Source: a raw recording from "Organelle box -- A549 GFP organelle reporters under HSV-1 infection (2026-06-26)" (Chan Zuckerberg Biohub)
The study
Live A549 human lung adenocarcinoma cells, each well carrying one GFP-tagged organelle marker, are left uninfected or given mCherry-tagged herpes simplex virus 1 (HSV-1) at MOI 3 and imaged on a spinning-disk confocal.

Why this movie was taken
It is one of 32 infected fields (wells B2, C2) filmed with this marker, alongside 9 uninfected fields (well A2), collected as a general resource and not chosen for what it shows. Four panels show one field. Top left: GFP-tagged H2BC21, a chromatin marker, as a maximum projection that may not span the cells' whole depth. Top right: label-free phase, one plane. Bottom left: viral mCherry, which fills infected cells, one plane. Bottom right: Hoechst (DNA), one plane. There are 7 frames, at 0, 3, 6, 9, 12, 15 and 18 h after virus was added; 0.352 µm per pixel. Contrast is fixed, with gamma 0.7 on fluorescence; the brightest parts can saturate. Bleaching, drift and focus are uncorrected. Cells can move, divide or detach unseen between frames. Fields of one well may overlap and are not independent replicates.

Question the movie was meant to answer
Do the chromatin marker, DNA stain, cell shape and viral mCherry signal change over 18 h after HSV-1 is added, and if so when and in which cells?

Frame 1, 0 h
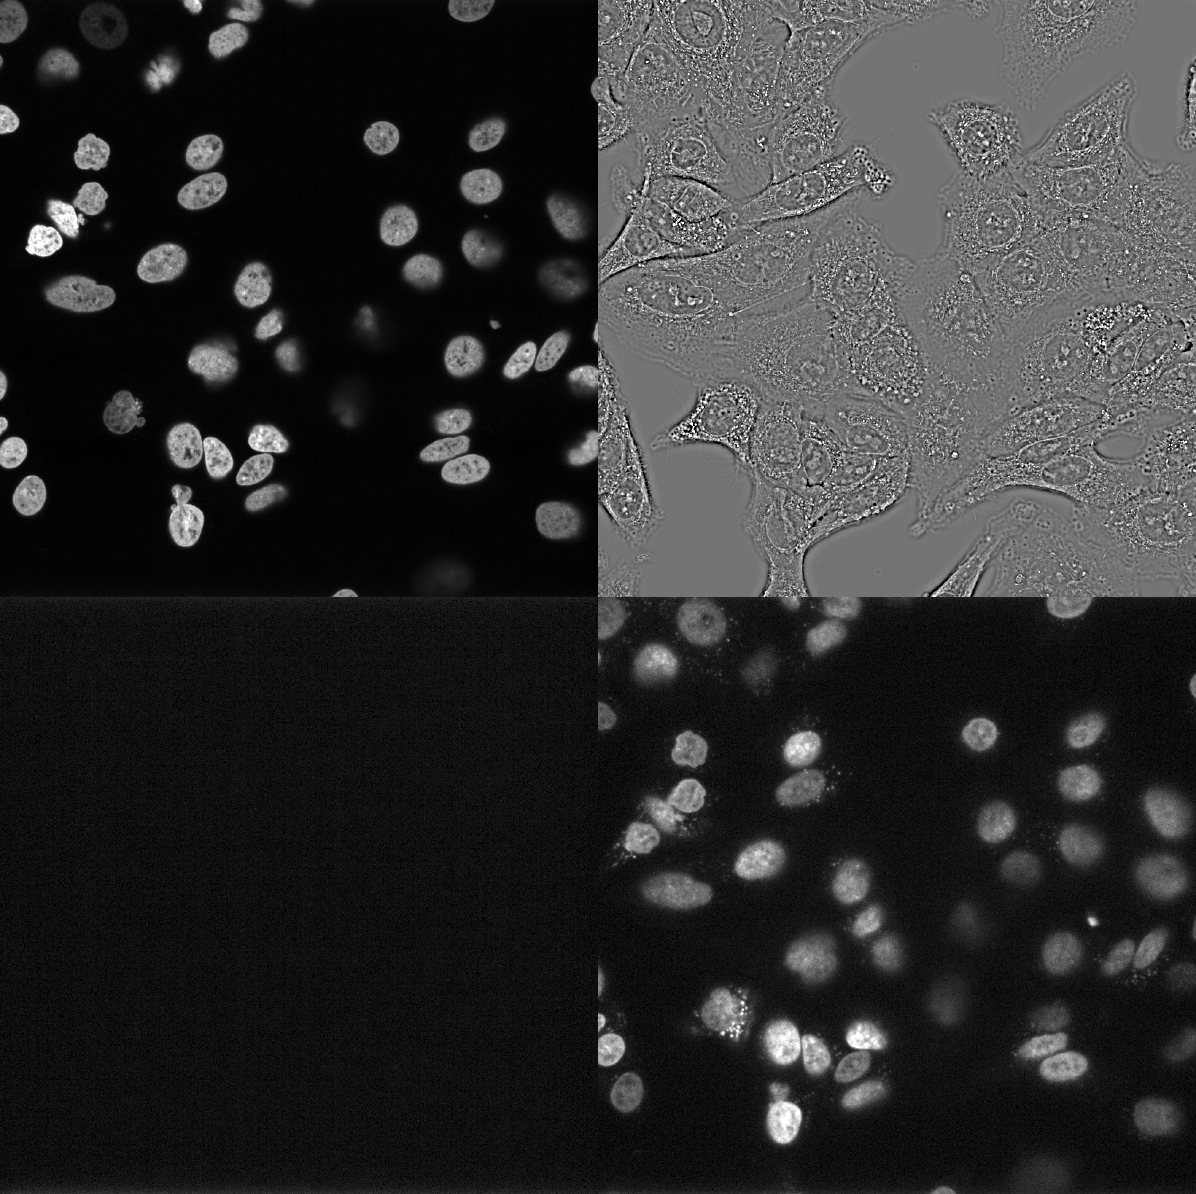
These A549 lung carcinoma cells package their DNA into nucleosomes, and the GFP-tagged H2B variant H2BC21 built into those nucleosomes reports where host chromatin lies, while Hoechst reports DNA itself. HSV-1 targets this compartment: in other work, capsids dock at nuclear pores and release their genomes, and viral replication compartments then expand in the nucleus, displacing host chromatin toward its rim (PMC6832731), while late infection rounds the cell. The experiment asks whether these cells follow that course, with mCherry marking those in which viral gene expression has taken hold.

At 0 h no cell shows mCherry above background, as expected before viral proteins can be made; this cannot tell us which cells have virus bound. The cells are mostly flat and spread in a patchy sheet with open gaps, and phase shows prominent nucleoli. In most oval nuclei, H2B is finely textured throughout, broken by dark holes that are probably nucleoli, and Hoechst fills the same nuclei.

The population is already uneven. H2B brightness varies, probably through differing expression and focal depth. Several nuclei are lobed, one carries a budded lobe, and one near the upper edge is a cleft, out-of-focus clump. That clump is probably a lobed interphase nucleus rather than a mitotic one, because its cell is flat and its Hoechst is dim. Such irregularities precede any viral effect, so they should not later be credited to infection.

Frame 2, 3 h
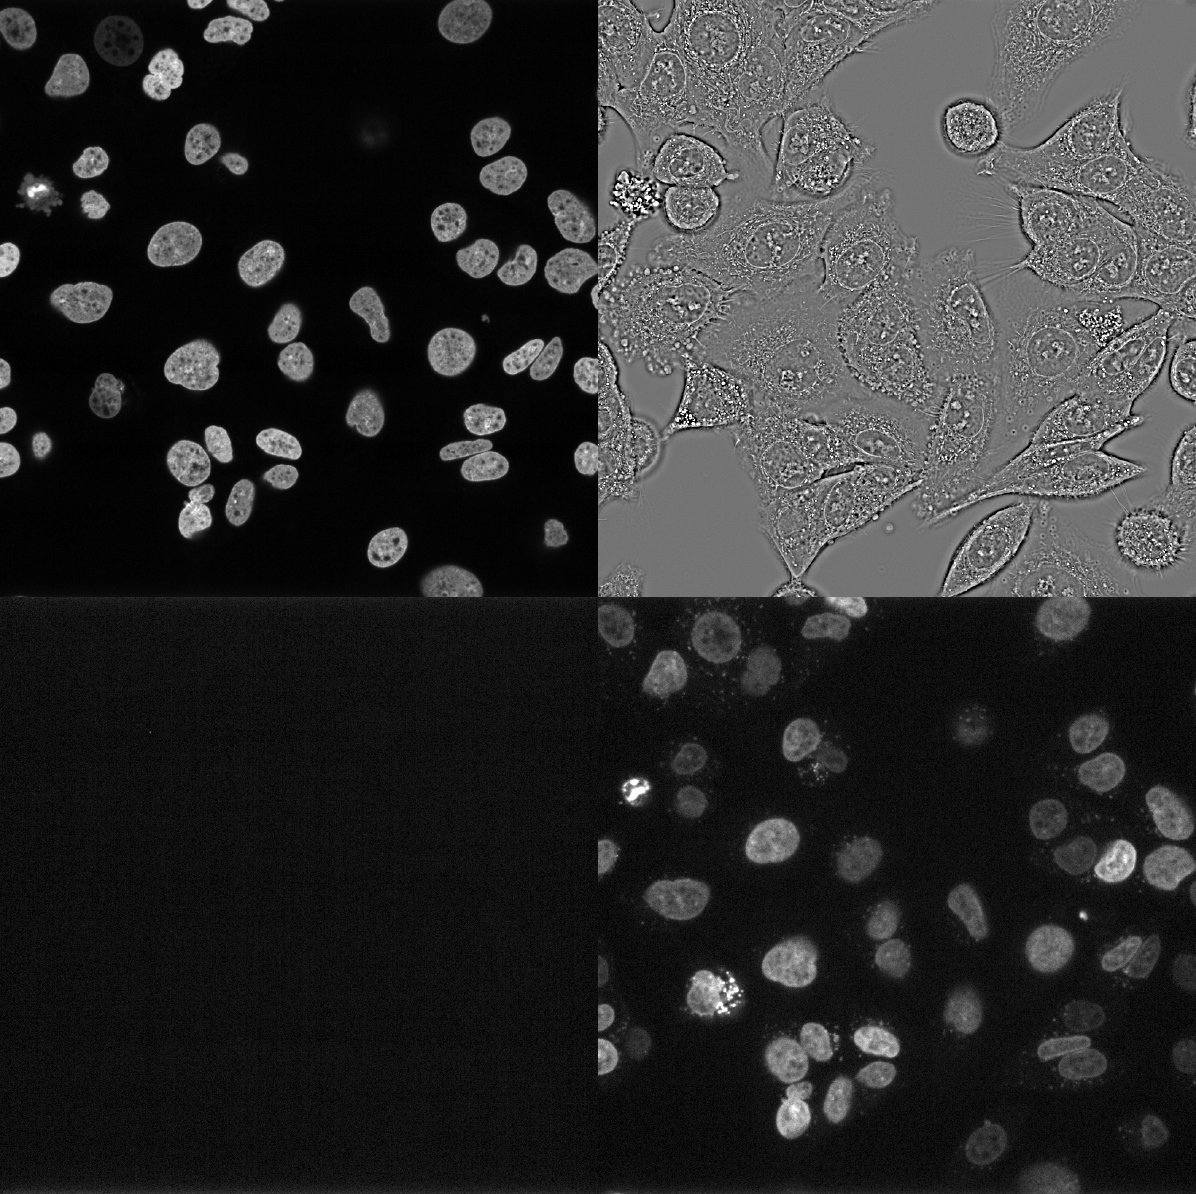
Some cells have begun to lose adhesion, but none yet shows viral expression: mCherry is still at background at 3 h. That does not exclude entry or early viral transcription, since the reporter needs time to be made and mature.

An isolated cell in the upper right gap and another near the lower right edge, both flat before, have rounded up, and so have two touching cells at the left. The lower-right cell bristles with fine retraction fibres, and its nucleus has shrunk to under half its projected area. Its chromatin is not visibly condensed into chromosomes, so mitosis is unlikely; an early viral effect or stress is possible. The field as a whole has not yet contracted. Beside the rounded pair, one cell has probably died by apoptosis, its DNA collapsed into intensely Hoechst-bright clumps and its body granular and blebbed. Such a death also occurs in an uninfected field by 3 h, so it need not be viral.

Most nuclei keep H2B throughout, with sharper dark holes. Better focus probably explains much of this, so replication compartments cannot be inferred. The cleft clump near the upper edge, now in focus, is a multilobed interphase nucleus, so its lobes were probably there at 0 h.

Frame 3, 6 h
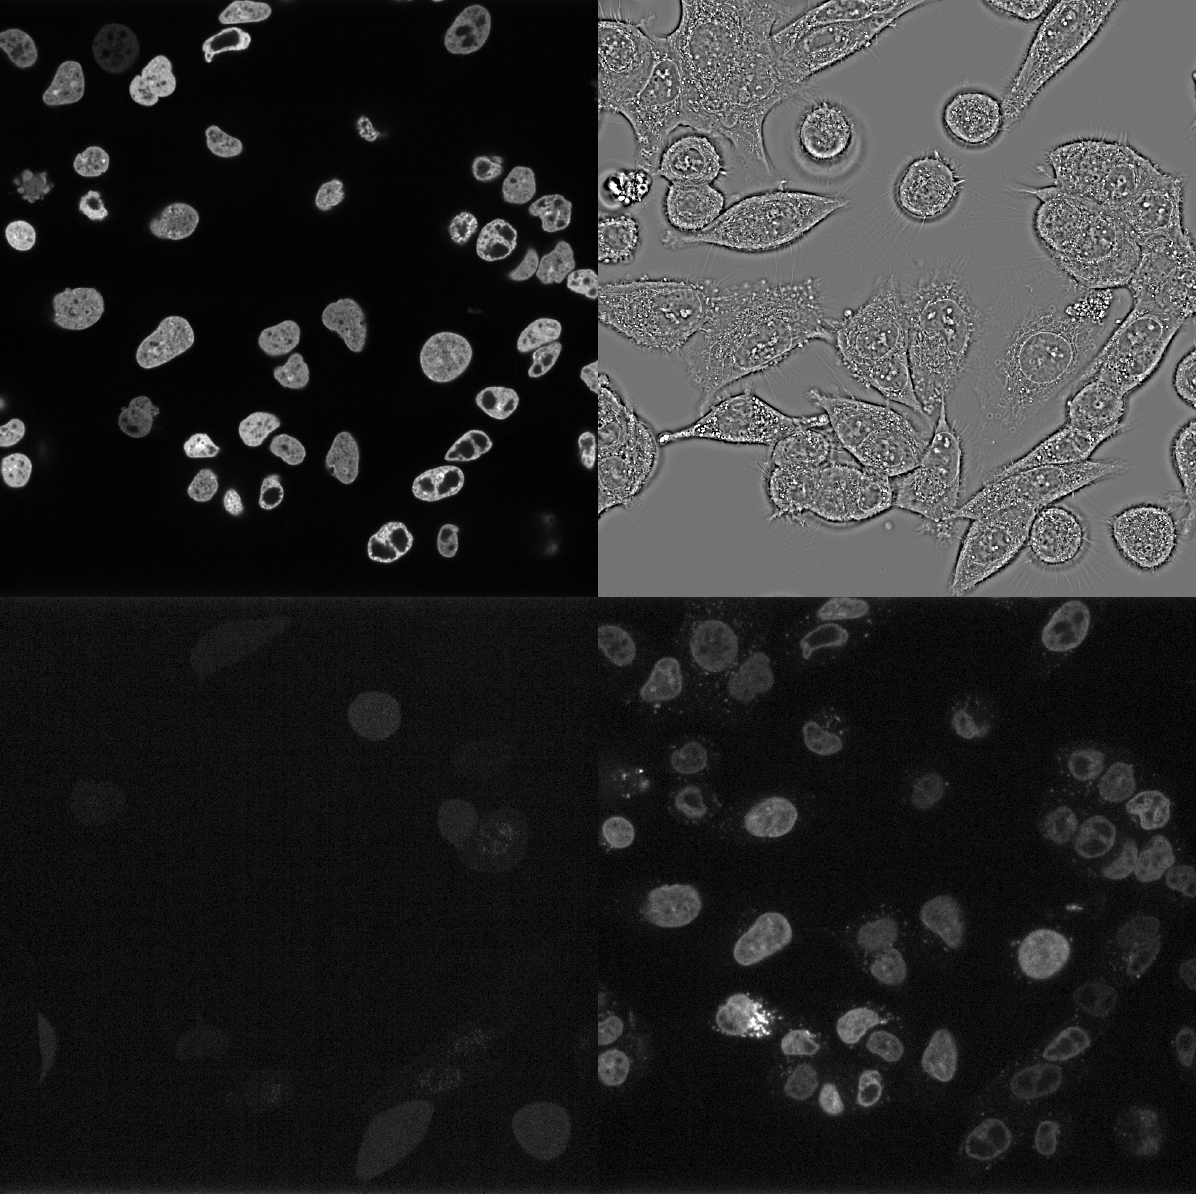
HSV-1 has switched to productive replication in a subset of cells. Between 3 and 6 h their nuclei go from finely textured chromatin to one, two or more large cavities, with H2B pushed to the rim and into thin septa, clearest in the cluster near the right edge and the cells at lower right. Hoechst is dim there too, so host DNA is excluded along with histone. These are probably viral replication compartments, too large and too sudden for nucleoli.

Faint mCherry has appeared mostly in the same cells, some with specks over the nucleus, perhaps assembling viral particles. The match is imperfect: about a third of the cavitated nuclei have no clear mCherry, including one at the upper right with several separate cavities, so the reporter often lags behind.

The two isolated cells rounded at 3 h are now mCherry-positive, favouring an early viral effect over mere stress. Other cells have rounded or contracted, including two rounded ones without clear mCherry, and the cell-covered area drops from about 69% to 59% of the field. Uninfected fields spread over the same interval, so the contraction is probably viral even where the reporter is still silent. Many flat cells keep intact chromatin, so infection is asynchronous.

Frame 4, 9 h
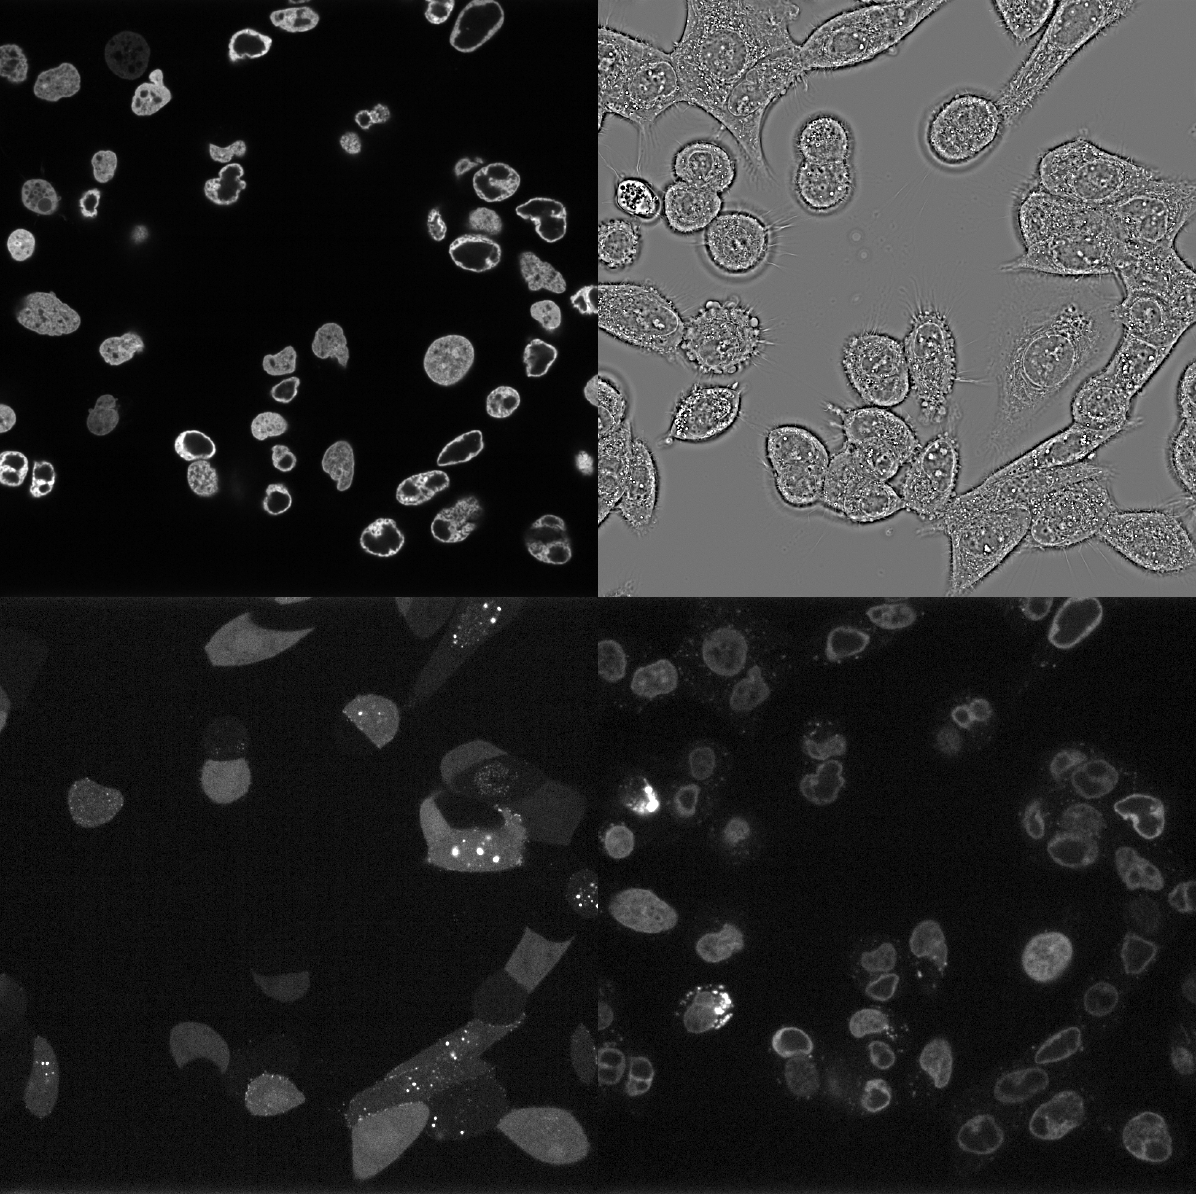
HSV-1 replication now dominates many nuclei, and viral protein output has climbed with it. In nuclei already cavitated at 6 h, separate compartments have apparently merged: septa of H2B are gone or broken, leaving one cavity bounded by a thin chromatin rim with a few clumps. The large upper-right nucleus, which had several separate cavities at 6 h without mCherry, is now a single ring, and mCherry has appeared in its cell. A nucleus in the central cluster apparently went from intact texture to a ring within one interval, and Hoechst shows the same rims.

mCherry has brightened sharply in most cavitated cells, and several now hold bright puncta, possibly sites of viral assembly or aggregates of the tagged protein. Some neighbours, including the large flat central-right cell, keep full chromatin and no mCherry, so infection remains asynchronous.

Rounding does not follow the reporter cell by cell. The mCherry-positive cell at the lower right has re-spread, so rounding is reversible, while a flat left-central cell has contracted and blebbed without mCherry or large cavities. Overall the covered area still shrinks, to about 54% of the field, while uninfected sheets hold or widen theirs, so contraction remains best read as an effect of infection.

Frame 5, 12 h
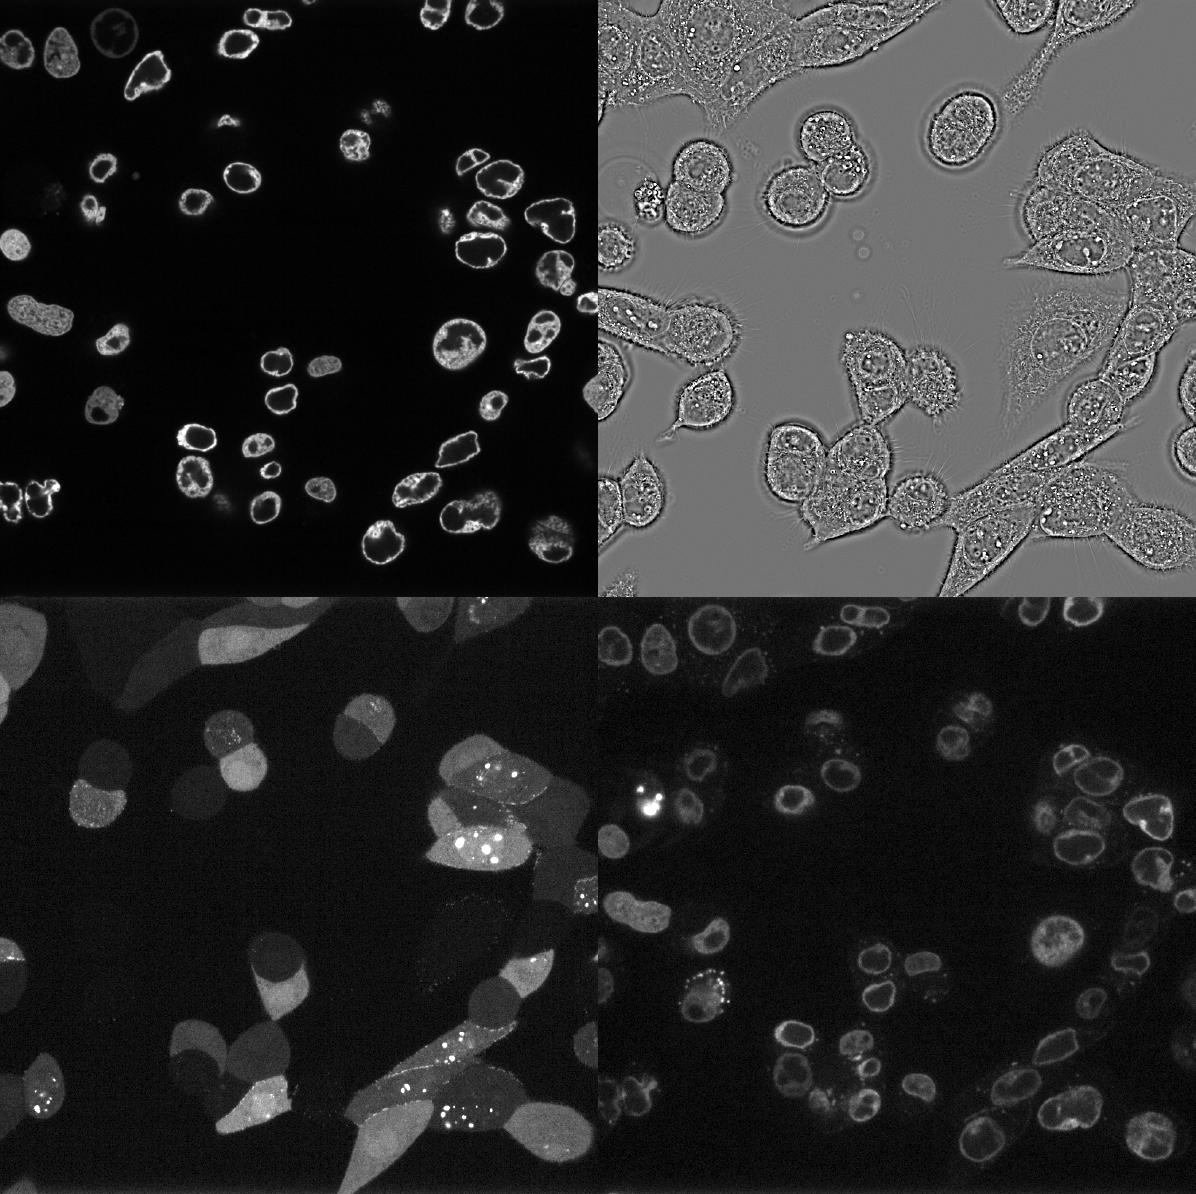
A second group of cells has apparently entered viral DNA replication, so most nuclei in the field now have cavities. The large flat central-right nucleus, intact at 9 h, has opened an irregular cavity with H2B clumped inside and at its edge, though Hoechst still fills its interior. Its mCherry is little more than faint specks along the cell margin, supporting the idea that nuclear remodelling precedes strong reporter signal; the specks may be viral particles bound at its surface. Several nuclei at upper left and in the central cluster also went from textured to ringed, and mCherry has appeared in cells of both groups. At the left, two contracted cells have opened their first cavities with almost no mCherry, one of them the cell that blebbed at 9 h.

In earlier-infected cells viral protein keeps accumulating. The brightest right-hand cell has large mCherry foci over its nucleus that match phase-bright bodies, so they are probably dense protein assemblies, viral or aggregated. Two lower-left nuclei have become lobed, perhaps because their envelopes are distorting.

Contraction is still separable from visible replication: two central cells have drawn in and their nuclei have shrunk to about half their projected area, without clear mCherry or large cavities. The elongated left nucleus also keeps full chromatin, so these cells are either lagging or uninfected.

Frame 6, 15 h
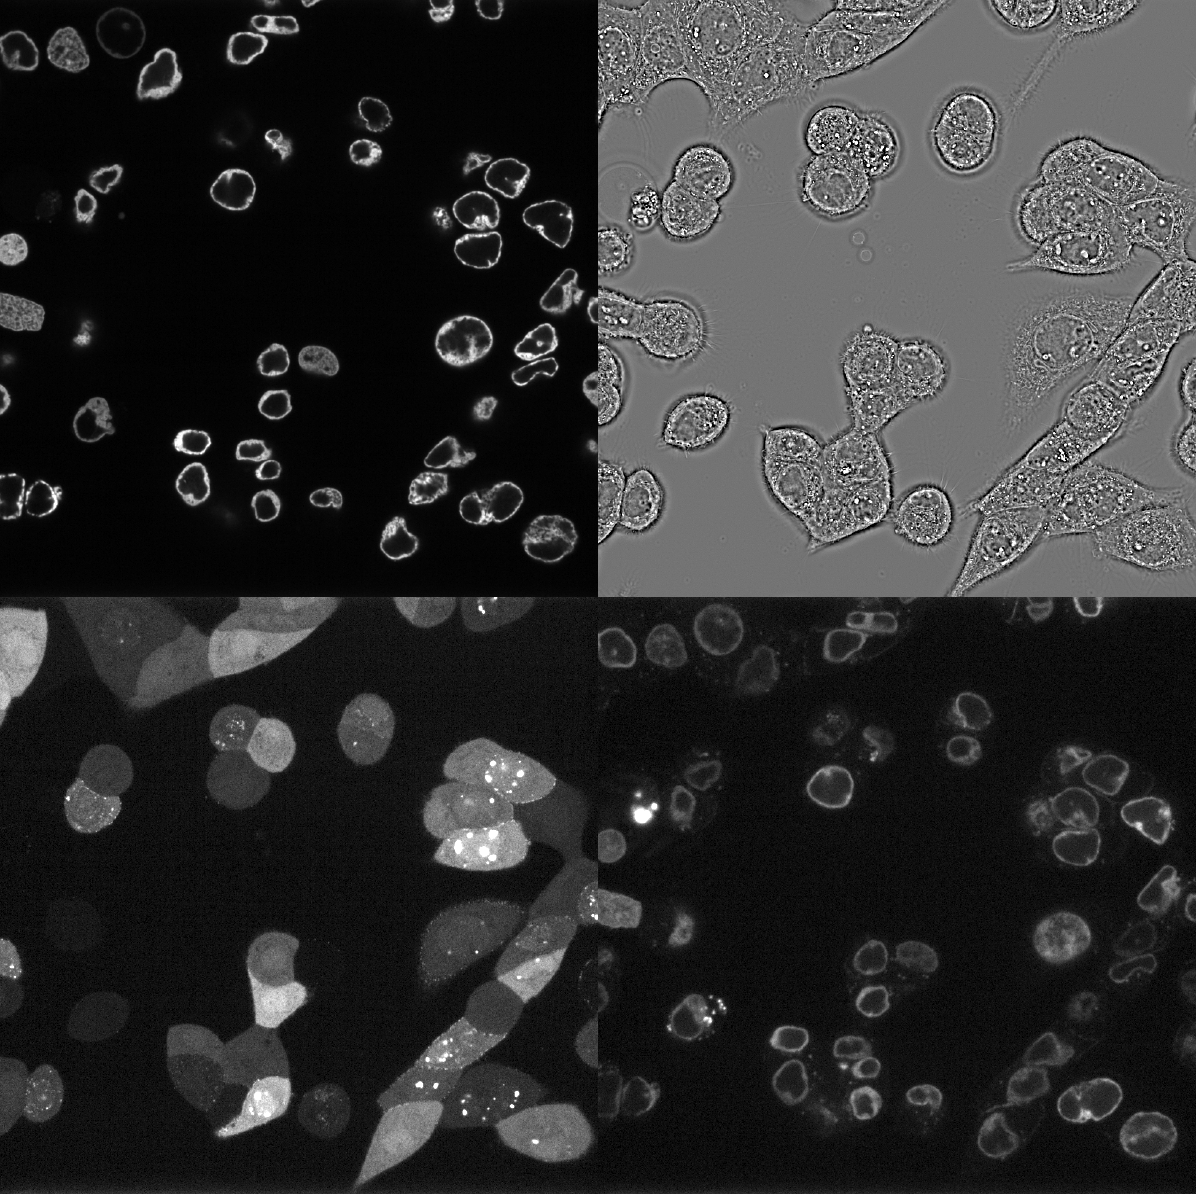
Viral expression is catching up with nuclear takeover in the late group. The large flat central-right cell, with only mCherry specks at 12 h, now fills with mCherry while its cavity has enlarged and its H2B retreated further to the rim. So nuclear remodelling came before strong reporter signal here. Its Hoechst has not followed: it still fills the interior, so DNA, host or viral, may remain where tagged H2B is depleted, although the two signals sample different depths. Upper-left cells have brightened too.

The round lower-central cell, contracted without clear mCherry at 12 h, proves to have been lagging, not uninfected: it now has faint mCherry with puncta and a cavitated nucleus. The two left cells that opened cavities by 12 h also gain faint mCherry, and in one the enlarged cavity displaces H2B to one side, repeating the order of nucleus first, reporter later. The other contracted central cell and the elongated left nucleus still keep full chromatin, without clear mCherry.

In earlier-infected cells, remaining H2B clumps thin to rings and mCherry foci are more prominent. Sharp differences in mCherry between touching neighbours have lessened in the rounded upper pair and the right cluster. In the pair a seam still divides the two cells, so the dim one has more probably caught up than fused with its neighbour.

